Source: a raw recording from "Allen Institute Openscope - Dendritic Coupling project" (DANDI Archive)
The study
Awake, head-fixed mice, free to run on a wheel, viewed Gabor-patch sequences and natural movies to which they had been habituated and whose patterns were violated in later sessions. A dual-beam two-photon mesoscope recorded two depths of a visual cortical area at once. The study asks whether coupling between apical dendrites and somata depends on how well visual input matches predictions.

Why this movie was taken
It is one of many recordings, not chosen for what it shows. Male mouse 661749 (Cux2-CreERT2;Camk2a-tTA;Ai93, 101 days), primary visual cortex; GCaMP6f in layer 2/3 pyramidal neurons, brighter when calcium rises. Left: nominal 60 µm, aimed at apical dendrites (may include upper somata). Right: 180 µm, aimed at cell bodies. Bright cells can ghost at the same spot in the other panel. Clip 0 to 50.12 s, 160 frames, each averaging 3 raw frames (9.5 Hz); motion-corrected and denoised by the authors; fixed contrast per panel; scale not recorded. Gabor sequences throughout (four 0.3 s images, 0.3 s blank, every 1.5 s); violating sequences 7.8–13.5, 27.3–30.0 and 42.3–48.1 s. Running mainly about 5–12.5, 17.5–25 and 37.5–45 s.

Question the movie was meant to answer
How does activity in each plane, and its relation between planes, vary with regular versus violating sequences and running?

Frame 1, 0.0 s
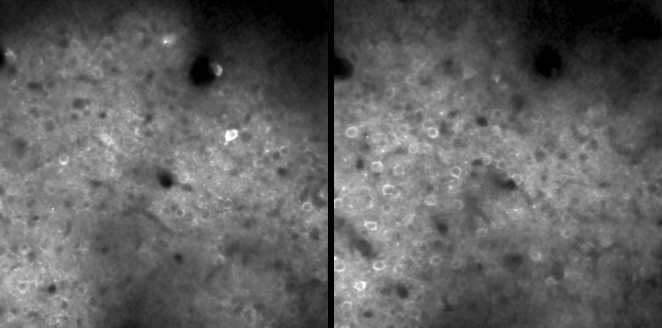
Layer 2/3 pyramidal neurons of primary visual cortex receive feedforward visual drive largely on basal and proximal dendrites, while their apical tufts, reaching toward layer 1, collect much of the long-range feedback. Theories of predictive processing propose that comparing these streams signals a mismatch, so the experiment asks whether unexpected Gabor images, or running, alter activity in the two compartments and their coupling. Spikes and strong dendritic depolarization admit calcium, which GCaMP6f reports over tenths of a second, more slowly than spikes themselves.

At the deeper level, many somata appear as rings because the indicator fills cytoplasm but is largely excluded from the nucleus. The shallower plane is dominated by fine-textured neuropil, probably mixed dendrites and axons, yet it also holds ringed somata, so it is not a pure dendritic sample. Penetrating vessels probably make the dark holes at similar positions in both planes, and a surface vessel probably shades the dim corner.

The mouse is in a regular-sequence period before its main running bout. One shallow soma far outshines its neighbours and several deep somata are moderately bright, but a single frame cannot separate elevated calcium from high resting indicator expression. No dendrite can yet be assigned to a soma.

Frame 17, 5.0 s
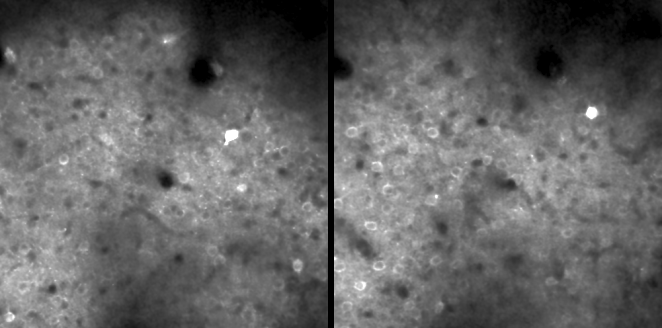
A few layer 2/3 neurons fire in sparse bursts while most of the population stays near baseline. The outstanding shallow soma falls to a faint ring by 2.5 s, so its initial brightness was largely a calcium transient, now decaying as calcium is buffered and extruded. The steadily bright deep rings barely change, which points more to indicator level than to firing.

After a quiet stretch from 2.5 to 4.1 s, that shallow neuron brightens again from 4.4 s and saturates at 5.0 s. A second shallow soma, which flashed at 0.6–0.9 s, brightens too, along with others near the field edges. One deep soma, inconspicuous at 4.1 s, starts to rise by 4.7 s and now saturates, probably from a burst of spikes. It has no equally bright match at the same spot in the shallow plane, so ghosting does not explain it.

Sequences are still regular, so violation cannot be the cause. Counting back from the recorded violation times, sequences began at 0.3 and 4.8 s; the second shallow soma's two flashes each follow an onset within about 0.3 s, which suggests Gabor drive. The first shallow neuron begins to rise before the 4.8 s onset and the deep one at about that time, near running onset, so arousal-linked neuromodulation or spontaneous firing fits them at least as well.

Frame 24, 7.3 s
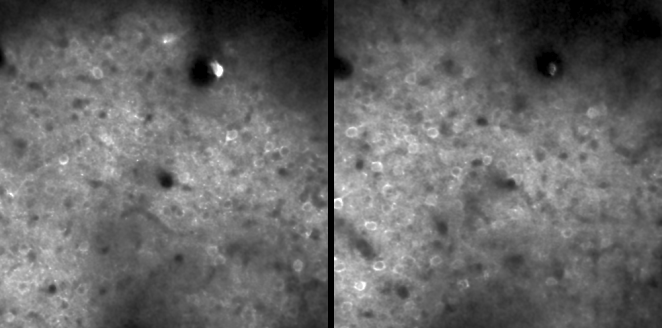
As running begins, layer 2/3 activity widens modestly, with different cells taking over in turn. The active deep soma falls from saturation at 5.4 s to a faint profile by 6.3 s, as expected when firing stops and calcium is cleared. At least five other deep somata or small processes flash between 5.4 and 6.3 s, far more than in the quiet stretch before. The outstanding shallow neuron stays saturated until 6.3 s, probably through further spikes, then returns to a ring by 7.3 s. A shallow soma near the field edge peaks around 5.7 s. The second intermittently active one flashes again at 6.6 s, again just after a sequence onset (6.3 s), strengthening the case for Gabor drive.

At 6.9 s a shallow soma beside the large vessel abruptly brightens, and it remains bright at 7.3 s. The faint spot inside the vessel's shadow in the deeper plane lies at the same position and is probably its ghost, not dendrite–soma coupling.

All this precedes the first violation. Diffuse neuropil signal climbs by about 4% from 4.1 to 7.3 s, nearly identically in both planes. Running-linked arousal could drive this, although crosstalk or slight tissue movement could contribute.

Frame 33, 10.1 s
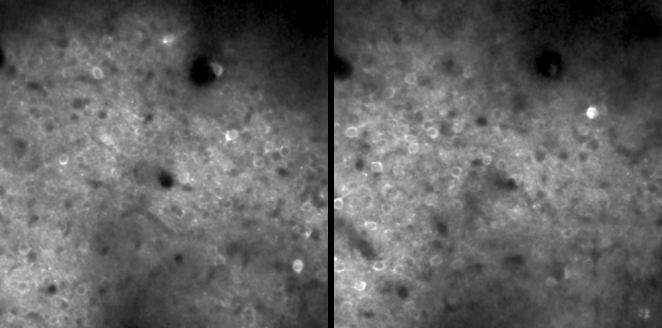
As the first violating sequence begins, with the mouse still running, a few deep layer 2/3 somata fire nearly together. At 7.9–8.2 s several brighten from inconspicuous levels, and most fade by 8.8–9.1 s, consistent with brief spike bursts. One soma at the field edge, with a process leaving it, stays brighter for longer, suggesting calcium reaches its proximal dendrite too.

Shallow activity follows a different course. The vessel-side neuron decays to a ring, and the spot in the deep vessel shadow dims with it, supporting the ghost reading. The field-edge shallow soma rises again by 8.2 s, stays near saturation through 9.8 s, probably from sustained firing, and then declines. By 10.1 s the deep soma that fired near running onset saturates again, without a shallow match.

In related work the unexpected image comes fourth (PMC10860604), which here means 8.7 s. The 8.2 s cluster therefore came too early to report the violation; it follows the sequence onset at 7.8 s, so ordinary Gabor drive, probably helped by running, fits better. Neuropil peaks near 8 s, about 6% above its pre-running level, and by 10.1 s has fallen back although running continues.

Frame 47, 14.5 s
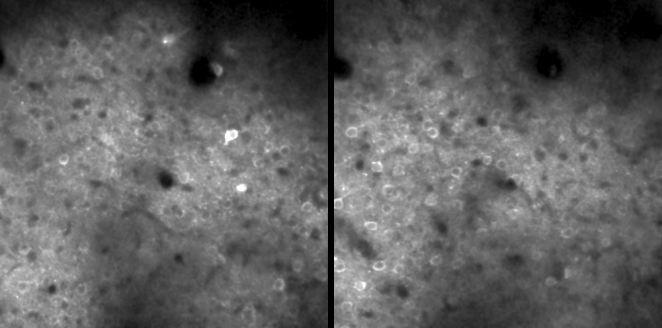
Layer 2/3 firing continues as brief, cell-specific bursts through the last violating sequences of this block, then gives way to a shallow volley once running and violations end. The deep soma that saturated at 10.1 s has lost most of its signal by 11.7 s. At 12.3 s two other deep somata saturate: one dims within about 0.6 s, while the edge cell stays saturated to 12.9 s. Its attached process brightens with it, the clearest evidence so far of calcium shared between a soma and its proximal dendrite, probably through back-propagating spikes.

The vessel-side shallow neuron fires again at 11.7 s, and the spot in the deep vessel shadow brightens too, again fitting a ghost. A short deep segment beside a ringed soma also lights up then without that soma.

A deep soma brightens at 13.2–13.6 s, near the fourth image of the last violating sequence, a candidate violation response. At 14.2 s, 0.4 s after a regular sequence began, three shallow somata brighten together, two to saturation, while a steadily bright deep ring rises modestly; all are fading by 14.5 s. One of the shallow cells had also flashed at 10.7 s, during violation and running, so neither condition is necessary. Their shared timing favours Gabor drive.

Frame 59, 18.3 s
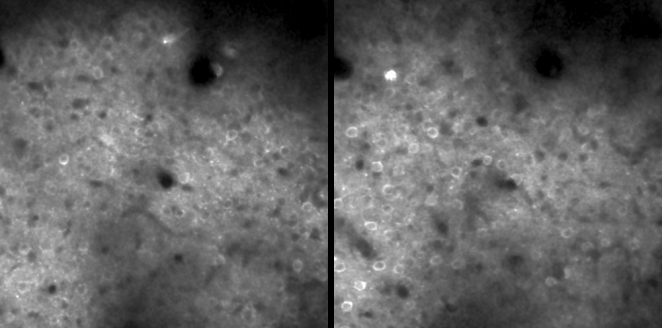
Layer 2/3 falls almost silent as the mouse rests, even though a regular Gabor sequence arrives every 1.5 s, then a few deep neurons become active around the second running bout. The sampled cells mostly do not respond visibly to each repeat, which fits sparse tuning and probably some habituation.

The two shallow neurons that saturated at 14.2 s recover at different speeds: one sinks into the neuropil by 15.1 s, while the other drops quickly at first but keeps a moderately bright ring for about 2 s. The slower cell probably had a larger calcium load or fired a few more spikes.

A deep soma near the edge vessel brightens weakly at 17.0 s, dims by 17.7 s and saturates at 18.3 s, probably a few spikes followed by a stronger burst. Another deep edge soma also brightens at 18.3 s, and a small deep spot, perhaps a cut dendrite, lights up at 17.0–17.3 s. The soma's first, weak rise precedes running, so running cannot have started it, though arousal might. None of these has a bright shallow counterpart. Neuropil dips to a low at 17.7 s and begins to recover by 18.3 s.

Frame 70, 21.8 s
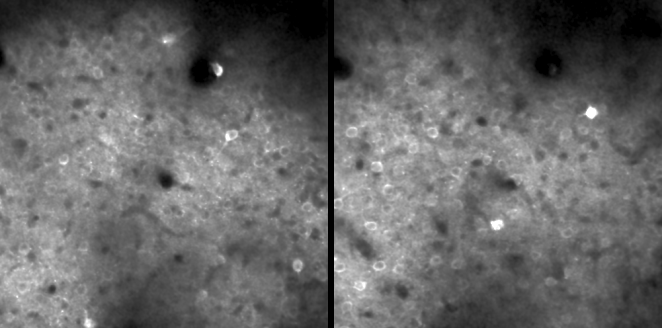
During the second running bout, one shallow layer 2/3 neuron stays active while its deep neighbours fire briefly and in turn. It saturates at 18.9 s and remains so through 20.5 s, longer than one short burst would usually last, so spikes probably kept renewing its calcium. It then decays to a bright ring. Its attached process also signals calcium, suggesting back-propagating spikes.

The deep soma near the edge vessel is fading by 18.9 s, when a different one flashes. At 19.5 s the short deep segment that lit up at 11.7 s brightens again, and once more its adjacent ringed soma does not; it may belong to an out-of-plane neuron or mark a local event. A deep spot with the shape and position of the saturated shallow soma also appears then, and is probably its ghost.

After a quieter moment, the vessel-side shallow neuron reactivates at 21.1 s. By 21.8 s two deep somata and a shallow edge soma saturate. One of the deep pair is the cell that fired at 5.0 and 10.1 s, so all three of its bursts began near or during running. Sequences are regular, so violation is not needed. Neuropil rises about 4% from 20.8 to 21.8 s in both planes, just after a sequence onset, so Gabor drive and running both probably contribute.

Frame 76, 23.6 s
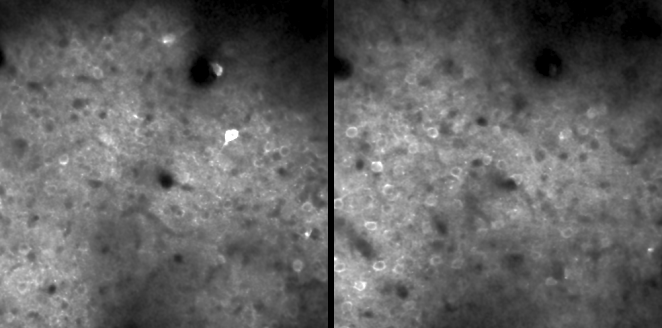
Layer 2/3 firing keeps moving between individual neurons as the second running bout continues, still under regular sequences. The two deep somata seen at 21.8 s stay near saturation at 22.1 s and are well into decay by 22.4 s, when a different deep soma saturates. That cell had been a steadily bright ring and is one again by 23.0 s. The earlier reading of such rings as indicator level needs refining: a high resting signal does not mean a cell is silent.

The shallow neuron with the attached process decays to a ring, brightens slightly, then saturates by 23.3 s with its proximal process, again fitting back-propagating spikes. This comes about 0.5 s after the 22.8 s sequence onset, and the vessel-side neuron rebounds in the same frame, so Gabor drive is plausible. A weak deep spot at the first neuron's position returns too, strengthening the ghost reading from 19.5 s.

Small points light up near the field edge, in the shallow plane by about 23.0 s and in the deep plane by 23.3 s. They are probably dendrites cut across; their offset argues against ghosting, but nothing shows that they are connected.

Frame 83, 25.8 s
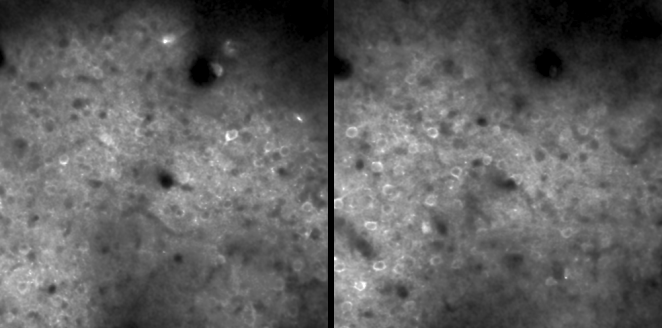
Layer 2/3 neurons continue to fire briefly and in turn as running ends, still under regular sequences. The shallow neuron with the attached process decays from saturation, then rebounds strongly at 24.9 s, probably a second burst about 0.6 s after the 24.3 s sequence onset, before falling to a ring by 25.8 s.

At 24.0 s two deep somata brighten strongly: the one beside a vessel dims by 24.3 s, while the edge cell, the one active during the violations, peaks at 24.3 s with its process bright. Its activity therefore does not require violation. A third deep soma brightens at 25.2–25.5 s and is back near baseline by 25.8 s. It is the one that fired at 13.2–13.6 s, and both times it fires when the fourth image is due, here in a regular sequence. It may prefer that image position rather than violation. The vessel-side deep soma brightens again at 25.8 s.

In the shallow plane, a short segment with no visible soma lights up at 24.3–24.6 s, fades, then brightens more strongly by 25.8 s. It is probably a dendrite crossing the plane; back-propagating spikes or a local dendritic event could each explain it. Neuropil falls by about 4% in both planes from 24.0 to 25.5 s as running stops.

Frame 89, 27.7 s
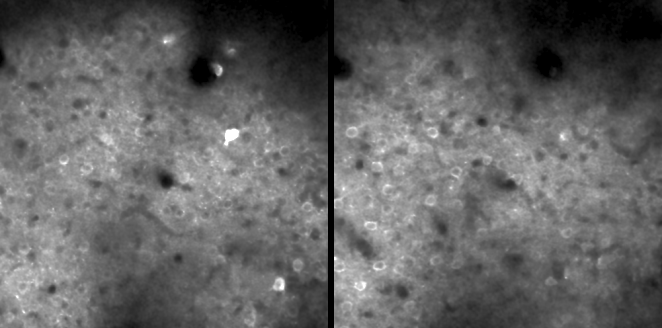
Shallow layer 2/3 neurons now fire together as the second violating block begins, with the mouse at rest. The neuron with the attached process brightens partway by 26.2–26.5 s, sags slightly, then saturates at 27.7 s together with its process. Probably a few spikes were followed by a stronger burst that back-propagated into the proximal dendrite. A deep spot reappears at the same position only near that peak, further supporting a ghost.

The vessel-side neuron flashes at 27.1 s, before the sequence begins, and is dimming by 27.7 s. A soma near the field edge jumps at 27.4 s and is near saturation at 27.7 s, and at least two further shallow somata rise more weakly in the same two frames. The violating sequence starts at 27.3 s, but its first three images should be ordinary if the unexpected one comes fourth. The shared rise within about 0.4 s of onset therefore fits Gabor drive, not mismatch.

The shallow dendritic segment fades by 26.5 s without its soma being identified. Most deep somata stay near baseline, so the planes again differ. Neuropil, however, rises in both planes, by nearly 4% in the shallow one, between 26.5 and 27.7 s, so the diffuse signal follows the sequence onset too.

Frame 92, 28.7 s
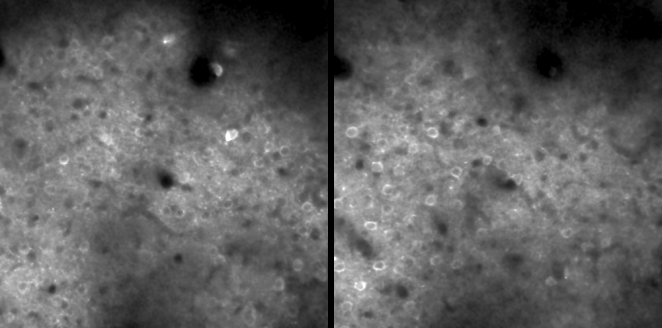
Shallow layer 2/3 neurons mostly clear calcium during this first violating sequence of the second block, and after one brief new transient no sampled cell strongly joins in. The neuron with the attached process is still saturated at 28.1 s, then falls to a bright ring by 28.7 s as its process fades. The field-edge soma loses about half of its signal by 28.1 s and most of it by 28.4 s, probably after a short burst. At 28.1 s its neighbour peaks modestly, before dimming over the next 0.6 s, so the two fire in turn rather than together. The vessel-side neuron also declines.

If the unexpected image comes fourth, it appears at about 28.2–28.5 s. The neighbour's rise is too early for it, and little new follows by 28.7 s, although sparsely tuned responders could lie outside these planes.

The deep spot weakens sharply by 28.1 s while its shallow counterpart still looks saturated. Clipping hides the source's fall: the unclipped rim of the shallow cell has already lost more than half of its peak signal, so the spot tracks it and a ghost remains the likely reading. Neuropil falls by about 4% from its peak just after sequence onset, and deep somata stay mostly quiet.

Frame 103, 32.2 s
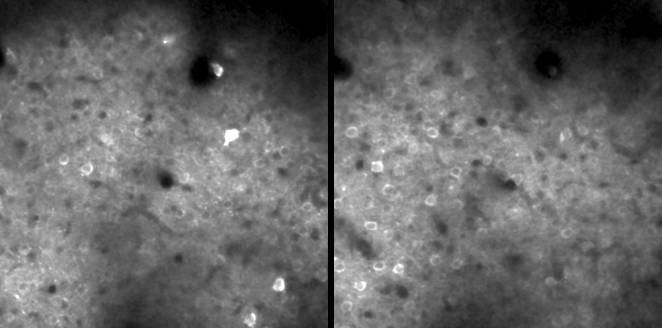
Several layer 2/3 neurons fire nearly together after a quiet spell, one of the broadest co-activations so far, although the mouse rests and sequences are regular again. The shallow neuron with the attached process decays to a ring by 29.9 s and stays there until 31.5 s. By 32.2 s it saturates, its process bright, as three other shallow somata brighten. The vessel-side neuron is already bright at 31.8 s. Two deep somata rise too, without shallow matches, so ghosting cannot explain them. The deep spot matching the process-bearing neuron returns, again fitting a ghost.

A sequence began at 31.8 s, so its early images probably drove this shared activity, as at 14.2 and 27.4–27.7 s; the preceding regular sequence drew little from these cells. A spontaneous network event or brief arousal remains possible. Neuropil climbs by about 5% between 31.2 and 32.2 s.

During the second violating sequence, a shallow soma flashes at 29.0 s, just after its onset. One ringed deep soma brightens at 29.9 s, when a fourth-image violation would fall, but flares more strongly at 31.2–31.5 s, when the regular fourth image is due. It is the cell that did so at 13.2–13.6 and 25.2–25.5 s, so image position explains it better than violation. A small deep spot, seen earlier at 17 s, flashes again at 30.6 s.

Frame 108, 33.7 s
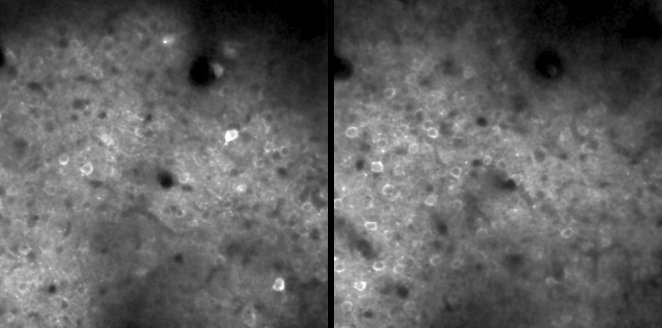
The co-activation breaks up within about 0.6 s as layer 2/3 neurons clear calcium, and then a smaller subset fires again. The second shallow soma at the field edge and the vessel-side neuron dim sharply by 32.5 s. One active deep soma stays bright at 32.5 s but is a ring by 32.8 s. The process-bearing neuron decays more slowly, probably after a larger calcium load, and its deep spot disappears as it dims, again fitting a ghost.

At 33.4–33.7 s the process-bearing neuron, one field-edge shallow soma and a third shallow soma from the 32.2 s group brighten again, about 1.5 s after their shared peak. Another shallow soma, weakly active at 32.2 s, also rises at 33.7 s. A regular sequence began at 33.3 s, so the return of four shallow cells just after a second consecutive onset makes Gabor drive more likely than coincidence. The vessel-side neuron, the second edge soma and the deep cells do not return clearly, so drive is selective or variable. Neuropil falls by about 4% from its 32.2 s peak to 33.7 s, with a smaller bump near 33.1 s. The mouse is resting, so neither running nor violation is needed.

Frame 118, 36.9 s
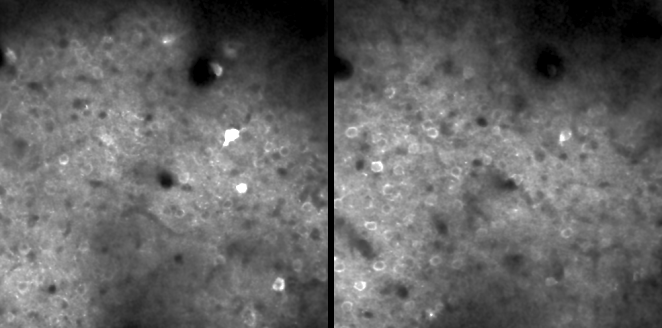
Several shallow layer 2/3 neurons now follow the Gabor rhythm, while others fire off it. The process-bearing neuron decays through 34.7 s, rebounds slightly at 35.0–35.3 s, is a faint ring by 35.9 s, then saturates with its process at 36.6–36.9 s. The soma that rose weakly at 33.7 s does so again at 35.0 s and saturates at 36.9 s, when the field-edge soma also returns. A further shallow soma repeats at 35.0 s but not at 36.9 s. Sequences began at 34.8 and 36.3 s, so each rise starts within about 0.3 s of an onset. Recurrence over four consecutive sequences makes Gabor drive much likelier than coincidence, although response size varies and some cells skip cycles, perhaps with cortical state.

The vessel-side neuron brightens by 34.7 s, one frame earlier than these cells, and has often fired off the rhythm, so spontaneous or other input remains plausible. A steadily bright deep ring saturates at 35.0–35.3 s and recovers by 35.9 s, again showing that such cells can fire.

The deep spot returns at 36.9 s beneath the process-bearing neuron, fitting a ghost. Neuropil rises about 3% between 36.3 and 36.9 s. Sequences are regular and running has not resumed.

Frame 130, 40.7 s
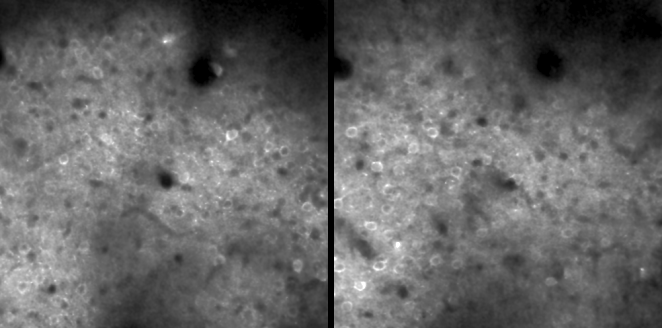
The Gabor-locked volleys in shallow layer 2/3 shrink as the third running bout starts, and the sampled population falls nearly quiet. The process-bearing neuron stays bright at 37.5 s, then clears calcium to a ring by 38.8 s and does not visibly return for the next two sequences. The shallow soma below it dims sharply by 37.5 s and saturates again at 38.1 s, soon after the 37.8 s sequence onset. This fits Gabor drive once more, but it too skips the next cycle. Running may change its gain, but earlier skips came at rest.

Another shallow soma and a deep edge soma also brighten at 38.1 s; the deep one fades more slowly. A deep soma near the edge vessel flashes at 38.8 s. The field-edge soma's neighbour rises at 39.4 s, peaks at 39.7 s and then declines, so it follows the 39.3 s onset and could also be Gabor-driven.

At 40.7 s two small deep spots light up without shallow matches, perhaps cut dendrites or the edges of somata. The deep ghost fades by 37.5 s in step with the unclipped rim of its source, although the shallow soma still looks bright. Neuropil peaks near 38.1 s and eases, staying a few percent above its lowest resting level.

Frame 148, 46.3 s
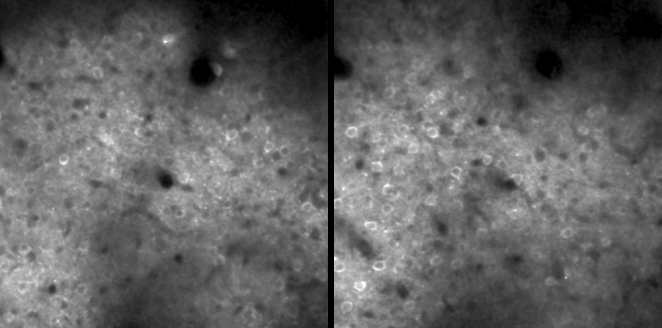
Deep layer 2/3 neurons fire in a small cluster during running before the violating sequences begin, and activity thins only after running ends. By 41.0–41.3 s three deep cells are bright: the two spots seen at 40.7 s, one of which swells to nearly soma size, and an edge soma that saturates. Sequences are still regular, so violation is not needed.

The process-bearing shallow neuron brightens partway at 41.3 s, sags, then saturates at 42.9 s, about 0.6 s after the first violating sequence began at 42.3 s and before its unexpected image, if that comes fourth (43.2 s). Separate bursts, at least the second perhaps Gabor-driven, fit better than sustained firing. It is a ring by 44.4 s and does not return with the next sequences.

The swelling deep cell fades by 42.6 s, then flares again at 43.5 s, near the expected fourth image. That makes it a candidate violation response, but its 41.0 s burst and failure to return by 45.4 s argue against a reliable one. A deep soma that fired at 8.2 and 36.6 s flashes at 44.1 s, again about 0.3 s after an onset (43.8 s), so it probably follows the early images.

Neuropil stays mostly raised during running, spikes to about 5% at 45.7 s just after a sequence onset, then drops back to near its clip median by 46.3 s.

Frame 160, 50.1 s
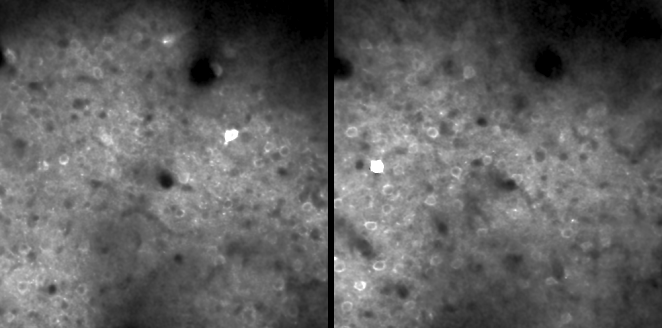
Layer 2/3 stays sparse through the last violating sequence, then two neurons fire strongly after regular sequences resume, with the mouse at rest. The process-bearing shallow neuron brightens at 47.0–47.3 s, just after the 46.8 s onset and too early for a fourth-image violation, and returns to a ring by 48.2 s. It skips the next sequence, then begins to brighten at 49.5 s and saturates with its process at 50.1 s. A regular sequence began only at 49.8 s, so this last burst started off the rhythm, even if Gabor drive then added to it.

Among deep somata, one flashes at 47.6 s, probably too early for the unexpected image. Two others brighten at 47.9 s, when that image is due, and fade by 48.9 s. One of them is the cell that has repeatedly fired at the fourth-image time in regular sequences too, so it need not report violation; the other is a single candidate. A further soma flashes at 49.5 s.

From 49.8 s a steadily bright deep ring saturates, and spots at its position in the shallow plane are probably its ghost. The paired bursts therefore do not show dendrite–soma coupling. Neuropil drops by about 4% between 47.3 and 49.2 s at rest, and no population-wide violation response is visible here.

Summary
Layer 2/3 pyramidal neurons combine local and feedforward drive with long-range feedback onto their apical tufts. GCaMP6f reports the calcium that enters with spikes and strong dendritic depolarization. Throughout the clip activity was sparse: single neurons rose from faint rings to saturation and usually cleared calcium within about 0.3–2 s. Diffuse neuropil varied by only a few percent, but it followed the Gabor cycle and was about 1.5–2% higher during running. One shallow neuron recurred most, bright at 0.3, 5.0, 14.2, 18.9–20.5, 23.3, 27.7, 32.2–33.7, 36.9, 42.9 and 50.1 s. Its proximal process often brightened with it, probably through back-propagating spikes.

Shallow somata often fired together just after a sequence began, most clearly at 14.2, 27.4–27.7, 32.2 and 36.6–36.9 s, all at rest. Deep somata fired mostly in turn, with small clusters at 5.4–6.3, 8.2, 21.8 and 40.7–41.3 s, all during running. The planes were quietest at 2.5–4.1 and 15–16 s. The clip ended with strong bursts in one shallow and one deep neuron.

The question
The movie answers this partly. Violation produced no visible population response: newly brightening cells near the fourth image, where the unexpected one appears in related work (PMC10860604), were no more frequent in violating than in regular sequences in either plane, though only ten violating sequences were shown. Candidates at 29.9, 43.5 and 47.9 s are weak. The 29.9 s cell, one of two at 47.9 s, also fired at the fourth-image time in regular sequences.

Running affected the planes differently. Deep onsets were nearly twice as frequent during running (about 2.4 against 1.3 per second), mainly in the first two bouts, whereas shallow onsets did not increase. Neuropil rose in both planes. In another recording from this mouse, under natural movies, onsets in both planes rose with running. Most layer 2/3 excitatory cells need not behave alike, and arousal, gain and movement of the tissue cannot be separated here.

The planes were often active independently. Apparent matches, at the vessel-side neuron, the process-bearing neuron and the deep soma at 50.1 s, share shape and strength with their sources and are probably ghosts. Neuropil was almost identical in both planes, so crosstalk or shared movement may contribute. The shallow plane contains somata and no dendrite was traced to a deep soma, so dendrite–soma coupling is unanswered.

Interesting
1. Shallow activity is locked to the Gabor cycle. About 58% of shallow onsets fell in the third of the cycle just after a sequence began, far more than chance, while deep onsets as a group showed no significant locking. One shallow soma's main rises all began within about 0.3 s of an onset, although it skipped many repeats. This could mean selective drive with gain set by cortical state. Confidence is high for the locking, low for the cause of skips. Align each cell to true stimulus times over many trials, with pupil and running as covariates.

2. One deep soma fired at about the fourth-image time in regular (16.4, 25.2–25.5, 31.2–31.5 s) and violating (8.5, 13.2–13.6, 29.9, 47.9 s) sequences. It may respond to a late position in the sequence rather than to surprise. Confidence is moderate, from seven events. Comparing its responses to expected and unexpected fourth images over a session would test this.

3. Short segments brightened without a visible active soma, in the deep plane at 11.7 and 19.5 s and in the shallow plane at 24.3–24.6 and 25.8 s. They could carry local dendritic events or back-propagating spikes from neurons out of plane. Confidence is low as to which. Sparse labelling with simultaneous soma and dendrite imaging of traced cells would separate them.

4. A steadily bright deep ring fired abruptly (22.4, 35.0–35.3, 50.1 s). Its high resting signal could reflect more indicator or higher resting calcium. Confidence is high that it can fire, low on the cause. A calcium-independent red reference or lifetime calcium imaging would distinguish these.

